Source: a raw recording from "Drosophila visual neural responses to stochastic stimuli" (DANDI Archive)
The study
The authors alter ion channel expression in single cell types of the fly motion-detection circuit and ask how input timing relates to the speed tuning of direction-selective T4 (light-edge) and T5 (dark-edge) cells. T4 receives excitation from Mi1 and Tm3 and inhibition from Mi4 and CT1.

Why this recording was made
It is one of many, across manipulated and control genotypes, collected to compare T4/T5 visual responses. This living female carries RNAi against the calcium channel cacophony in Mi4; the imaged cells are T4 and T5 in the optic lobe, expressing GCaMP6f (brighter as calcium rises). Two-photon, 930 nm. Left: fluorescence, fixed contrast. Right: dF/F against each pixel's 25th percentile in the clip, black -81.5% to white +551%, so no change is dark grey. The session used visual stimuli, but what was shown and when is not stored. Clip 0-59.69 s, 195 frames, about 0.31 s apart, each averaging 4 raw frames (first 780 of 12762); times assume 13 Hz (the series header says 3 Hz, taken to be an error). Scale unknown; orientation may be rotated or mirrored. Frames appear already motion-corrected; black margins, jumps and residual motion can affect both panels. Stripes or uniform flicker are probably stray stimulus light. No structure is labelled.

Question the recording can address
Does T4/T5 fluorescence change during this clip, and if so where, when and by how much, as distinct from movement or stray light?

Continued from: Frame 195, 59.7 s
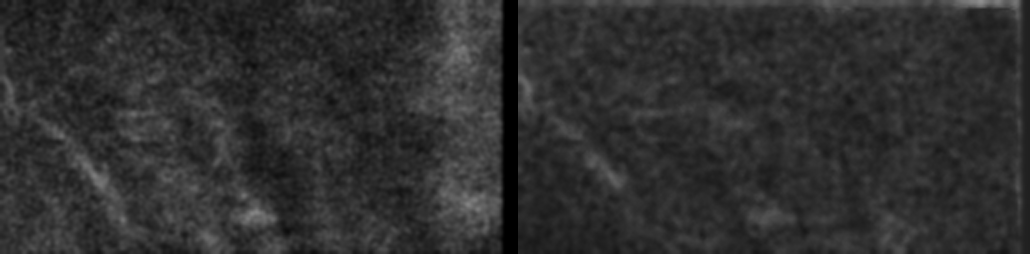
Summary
T4 and T5 compare differently timed inputs from neighbouring points in space, and depolarization raises their calcium, which GCaMP6f reports. Here Mi4, which inhibits T4, carries cacophony RNAi; the movie does not show whether that inhibition was weakened. Most processes rest near baseline, broken by local calcium rises. After a weak burst at 9.2-10.8 s, activity sweeps inward from the upper margin at 11.7-13.8 s and again at 24.0-26.2 s. It sweeps outward from the lower margin at 32.9-35.4 s and 45.2-47.7 s, each crossing taking about 2-2.5 s. Between sweeps, single sites stay or return active: puncta at 16.0-20.9 s, a curved process at 28-31 s, a lower varicosity at 36.0-39 s and a chain and curved cluster at 37.8-45.5 s. A burst at 57.5-59.7 s resembles that of 9.2-10.8 s. A slow field-wide glow, probably stray display light, rises from 8 to 13 s, 32.6 to 38 s and 57.5 to 59 s, and falls from 21 to 27 s and 46.5 to 51 s. Image losses at 2.2-3.4, 14.5-14.8 and 36.6-36.9 s are displacement or correction errors, not inhibition.

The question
Largely answered. T4/T5 fluorescence very probably changes, locally and repeatedly, from about twofold to the +551% dF/F ceiling, most sites rising and falling over about 0.3-2 s. The best evidence is the four sweeps: sites brighten and dim in place while the active region crosses most of the field and the tissue moves far less. Stray light adds similar amounts to dim and bright tissue, up to about +50% dF/F, so it cannot produce the local sites. Depth shifts remain possible, so amplitudes and extents are uncertain. Signals at 0.0, 2.2 and 14.5 s are unreliable. A visual origin for the sweeps is likely: five other flies, three of them controls, are active at the times of the first and third sweeps, and three clearly show all four, with the direction reversed between the first and second pair. The local activity between sweeps lacks such support. T4 versus T5 identity and any Mi4 effect cannot be determined here.

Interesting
1. The four sweeps may be light and dark edges moving in two opposite directions. Two occur as the stray light rises (11.7, 32.9 s) and two near or during its fall (24.0, 45.2 s), each falling-light sweep starting about 12.3 s after its rising-light partner and running the same way. T4 would then carry the first of each pair and T5 the second. Confidence in order and shared timing is high, in the T4/T5 assignment low to moderate. Aligning the full recording to stimulus logs, or labelling T4 alone, would test it.

2. Calcium persists differently between sites: the lower branch falls within about 0.6 s after 13.2 s, whereas the lower varicosity stays high for nearly 3 s from 36.0 s, with a rebound at 38.5 s. The lasting sites lie between sweeps and are mostly unmatched in other flies. Spontaneous firing, a response to a static display or compartment (dendrite versus terminal) may differ. Confidence is low to moderate because focus changes. Imaging in darkness with a calcium-independent marker would help.

3. Two of three apparent lurches coincide with or closely follow activity (14.5, 36.6 s); those beginning at 2.2 s do not. Self-generated motion or behavioural state might drive T4/T5, motion-correction errors may explain the jumps, or chance may. Confidence is very low. Filming the legs during imaging, in light and dark, would test this.

